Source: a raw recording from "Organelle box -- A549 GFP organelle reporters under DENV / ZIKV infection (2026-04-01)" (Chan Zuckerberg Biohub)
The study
Live A549 human lung adenocarcinoma cells, each well carrying one GFP-tagged organelle marker (SEC61B, TOMM20, EEA1 or CLTA), were imaged in 3D by spinning-disk confocal, uninfected or after adding Dengue or Zika virus, with two replicate wells per condition.

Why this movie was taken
It is one of 17 Zika fields (wells A5, A6) with the SEC61B marker, collected alongside 18 Dengue and 18 uninfected fields for comparison; it was not chosen for what it shows. This field is from well A6. Left: GFP-SEC61B, an endoplasmic reticulum marker, as a maximum projection that may not span the whole cell depth (gamma 0.7, fixed contrast; brightest parts can saturate). Right: label-free phase, one plane. Scale 0.352 µm per pixel. Only 4 frames, at 0, 6, 12 and 18 h after the first frame; filming began a few hours after virus was added, exact delay and dose not given. No channel reports which cells are infected, and there is no nuclear or viral label. Cells can move, divide or detach unseen between frames. Bleaching, drift and focus are uncorrected.

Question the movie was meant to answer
Do the distribution and brightness of the ER marker, and the shape and number of cells, change over 18 h in a Zika-exposed well, and how does this compare with the uninfected and Dengue wells?

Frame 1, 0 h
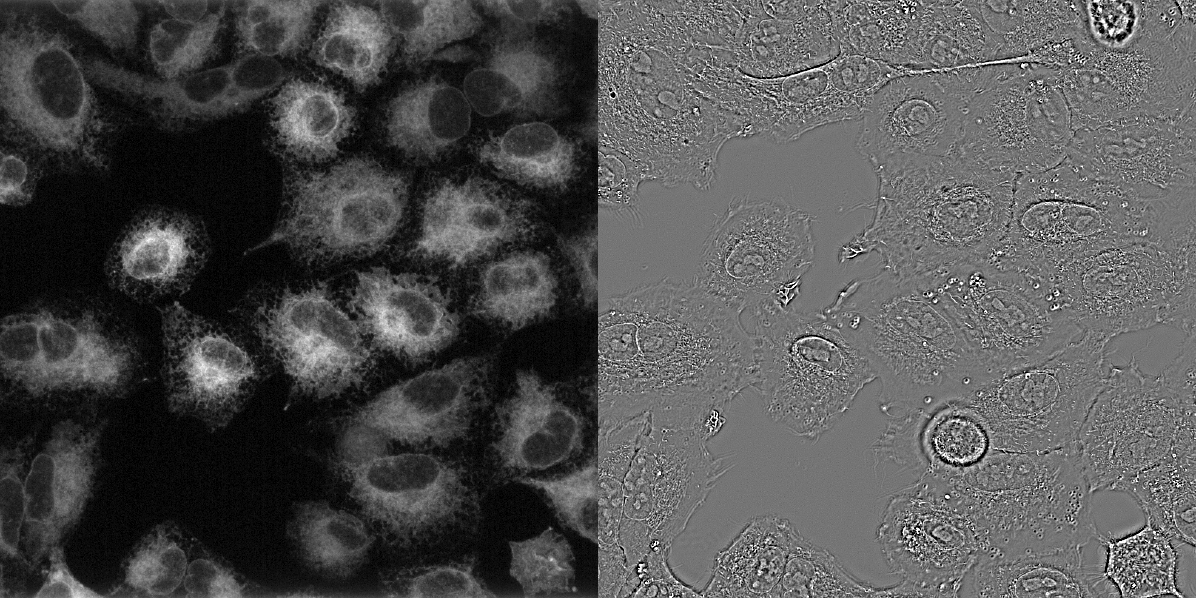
These A549 lung epithelial cells carry GFP on SEC61B, a subunit of the translocon through which ribosomes thread new secretory and membrane proteins into the endoplasmic reticulum (ER). The ER is one continuous membrane system: the nuclear envelope joins dense perinuclear cisternae and sheets, which give way to a tubule network kept open and moving by shaping proteins and microtubules. Zika depends on it: in other work, its polyprotein is made and inserted at the ER, its RNA is copied in invaginations of ER membrane, and virions bud into the lumen. The movie asks whether this load reorganises the ER or costs cells over 18 h.

At this point, a few hours after virus was added, most cells keep an ordinary ER: SEC61B outlines the nuclei, is densest beside them and thins into a lacy periphery. Most cells are flat and spread in an incomplete monolayer, with bare substrate between groups. Marker brightness varies severalfold; the compact, bright perinuclear cells may simply express more or be thicker, so brightness does not identify infection. Two round cells in phase could be dividing or detaching, and their weak ER signal may mean they sit above the projected depth. One shrunken, angular cell near the lower edge may be stressed.

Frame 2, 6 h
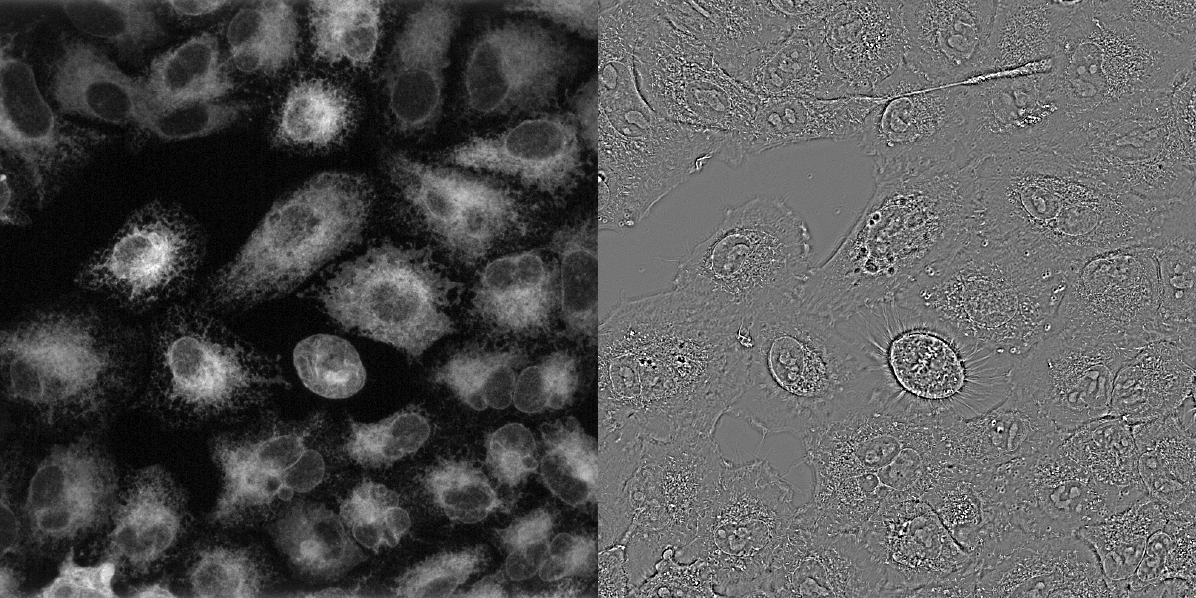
Over these 6 h the population keeps growing and spreading: bare substrate falls from about 12% to 5% of the field, leaving one main gap and a small one. Smaller cells now crowd the lower right. Both round cells seen earlier are gone from their places; division and respreading would fit, but detachment is not excluded.

One cell has rounded up, held by radiating retraction fibres. Its SEC61B fills a sharp-edged oval with internal sheets and no clear nuclear outline, as expected in mitosis, when the nuclear envelope merges into the ER; early death is less likely.

Several nuclei are lobed or have small SEC61B-rimmed satellites, probably micronuclei from faulty chromosome segregation. Two mirror-image neighbours, each with one, look like sisters. Lobed nuclei were already present at 0 h and also occur in uninfected wells, so Zika cannot be assumed.

ER gathering may be starting in one cell: near the lower edge, where a hazy, granular cell lay at 0 h, a dim cell now holds a rounded SEC61B clump beside its nucleus within otherwise even signal. It is an exception. The compact bright cells at the gap look much the same, and general ER collapse is not seen. One elongated cell has round perinuclear inclusions in phase, possibly vacuoles or lipid droplets.

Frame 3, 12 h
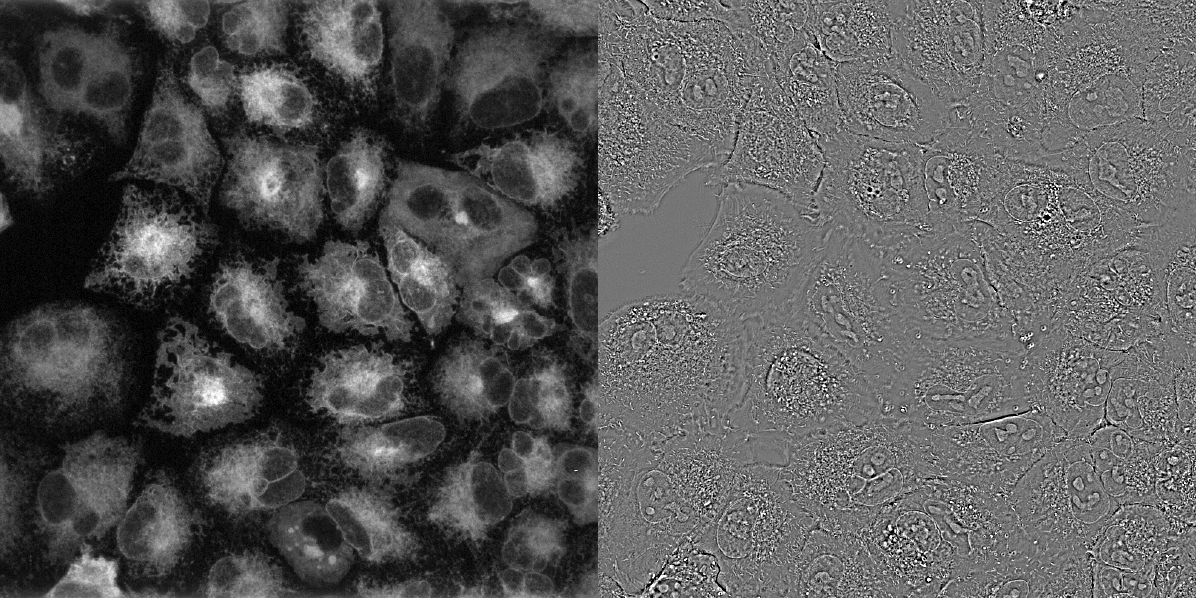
About ten cells now gather ER into a compact mass beside the nucleus, the clearest change so far. SEC61B forms a bright juxtanuclear focus, ring-shaped in one cell, and several indented or lobed nuclei have the hollow facing it. One compact bright cell at the former gap edge has gained such a focus while its peripheral ER has become perforated.

In other work, Zika replication complexes cluster on one side of the nucleus, at the microtubule-organizing centre, in most infected A549 cells by 24 h [PMC13288479], and one strain builds a ring-shaped, ER-rich compartment around the centrosome [PMC13517270]. Spreading infection is therefore a good candidate. Two uninfected fields at the same time show only a few cells with bright one-sided ER and ordinary networks elsewhere, while a Dengue field shows stronger masses in most cells. The uninfected cells are less crowded, so crowding and thicker cell centres are not fully excluded; they also have some indented nuclei, so nuclear shape alone is not a sign of virus.

Two cells lose their resolved network. A binucleate cell, probably the one with lacy ER at 0 and 6 h, now has diffuse SEC61B still excluded from its nuclei, with a bright clump between them near dense granules in phase. The dim cell near the lower edge now holds several clumps around a dark nucleus without a clear SEC61B rim. Aggregated or collapsed membrane would fit both.

The rounded cell has gone from its place, and spread cells now occupy the area, consistent with division. The gap keeps closing, with no widespread death.

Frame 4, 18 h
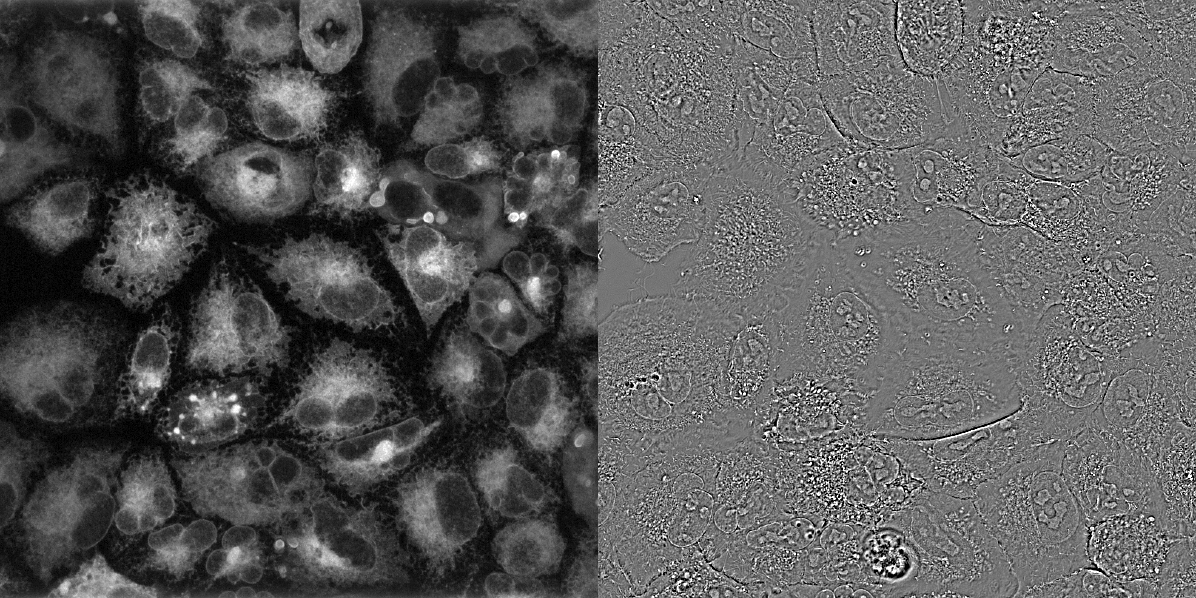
A subset of cells now packs ER membrane into discrete, dense bodies, a step beyond the 12 h juxtanuclear gathering. In the binucleate cell, several smooth, bright SEC61B spheres, the larger about 3 to 4 µm across, sit around nuclei set in dim, diffuse signal where the clump was. Below it, a cell with a rosette of nuclear lobes has traded a wedge-shaped mass for one smooth ball in even signal. A granular cell below the centre carries a cluster of bright puncta, where the cell with a bright focus and perforated periphery stood at 12 h, so it may be that cell or a daughter. One at the upper right has similar bodies.

Stacked membrane whorls, ER fragments or protein aggregates could look like this. Two uninfected fields carrying the same marker show almost no such bodies in attached cells, whereas Zika fields from both wells and a Dengue field do. That favours late infection or its stress over the marker alone, and argues against a Zika-specific structure, though no channel identifies infected cells.

The response is uneven: some cells keep a compact mass in the nuclear hollow, while others have a broad, lacy ER, so there is no uniform advance toward collapse.

One round, blebbed body in phase is probably a dying cell. It lies where the diffuse, clump-bearing cell near the lower edge stood at 12 h, with small SEC61B rings beside it, so that cell may have died. A smooth oval cell at the top, with retraction fibres and an irregular SEC61B-free centre, is probably mitotic. The population is almost confluent, with under 1% bare substrate, so any loss is outweighed by growth.

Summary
SEC61B marks the ER translocon, so it reports the membrane that makes secretory and membrane proteins and that, in other work, Zika remodels for replication. At 0 h most A549 cells have perinuclear ER thinning into a lacy periphery, in an incomplete monolayer. By 6 h the cells have multiplied and spread over much of the bare substrate. One is rounded on retraction fibres, probably in mitosis, several nuclei are lobed or have small satellites, and one dim cell already holds a SEC61B clump. By 12 h about ten cells gather ER into a bright juxtanuclear mass, often facing a hollow in the nucleus; some peripheral networks look perforated, and two cells lose their lacy network for diffuse signal with clumps. By 18 h a subset contains dense SEC61B spheres or puncta, while neighbours keep lacy ER. One blebbed cell is probably dying, and another is probably dividing. The population is nearly confluent, so its growth outweighs any loss. ER gathering fits spreading infection and is much weaker in the uninfected fields examined, but crowding and cell stress remain alternatives for individual cells.

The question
ER distribution changes: broad networks prevail at 0 and 6 h, juxtanuclear masses become common at 12 h, and dense bodies appear in a minority at 18 h. Brightness rises locally in these structures, with little change in the average over cell area; the maximum projection, saturation and cell thickness limit measurement. Visible cells rise from roughly 36 to 50, and bare substrate falls from about 12% to under 1%, with little visible death.

The comparison is partly answered. By a rough measure of locally bright ER per cell area, this field rises about 1.7-fold over 18 h, a Zika field from the other well about 2-fold and a Dengue field about 3-fold, with a large bright mass in most Dengue cells. Two uninfected fields show no net rise and almost no spheres or clumps. A second Zika field from this well does not rise by this measure, probably because very bright cells dominate it, but it shows the same masses and puncta. The uninfected fields also fill in (bare substrate from 35 to 43% down to 10 to 12%), but they never reach this density, so crowding is not matched. Indented or lobed nuclei occur in uninfected wells too. Only a few fields were compared, and nothing identifies infected cells, so no single cell's change can be assigned to Zika.

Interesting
1. Dim, diffuse SEC61B with bright clumps may mark failing ER. A cell near the lower edge looks this way at 6 and 12 h, and the blebbed body lies in its place at 18 h; the binucleate cell goes from lacy ER to one clump to several spheres. Confidence that this precedes death is low, because identity across 6 h gaps is not certain. Test: image every 10 minutes with a death dye, then use electron microscopy to separate membrane whorls from aggregates.

2. The ER mass often sits in the nuclear hollow, perhaps a centrosome-centred viral factory. In A549 cells, Zika replication complexes cluster at the microtubule-organizing centre, with aggresome features [PMC13288479]. Whether microtubules are needed is disputed: in HeLa cells, Zika compartments moved toward the nucleus without them [PMC10754076]. Test: stain viral NS3, double-stranded RNA and centrosomes, and depolymerise microtubules.

3. Lobed and satellite nuclei are frequent, suggesting missegregation or deformation. Some precede the 12 h change and some occur in uninfected wells, so baseline A549 instability is likely; a Zika contribution is speculative. Test: follow labelled histone through divisions in infected and uninfected cells.

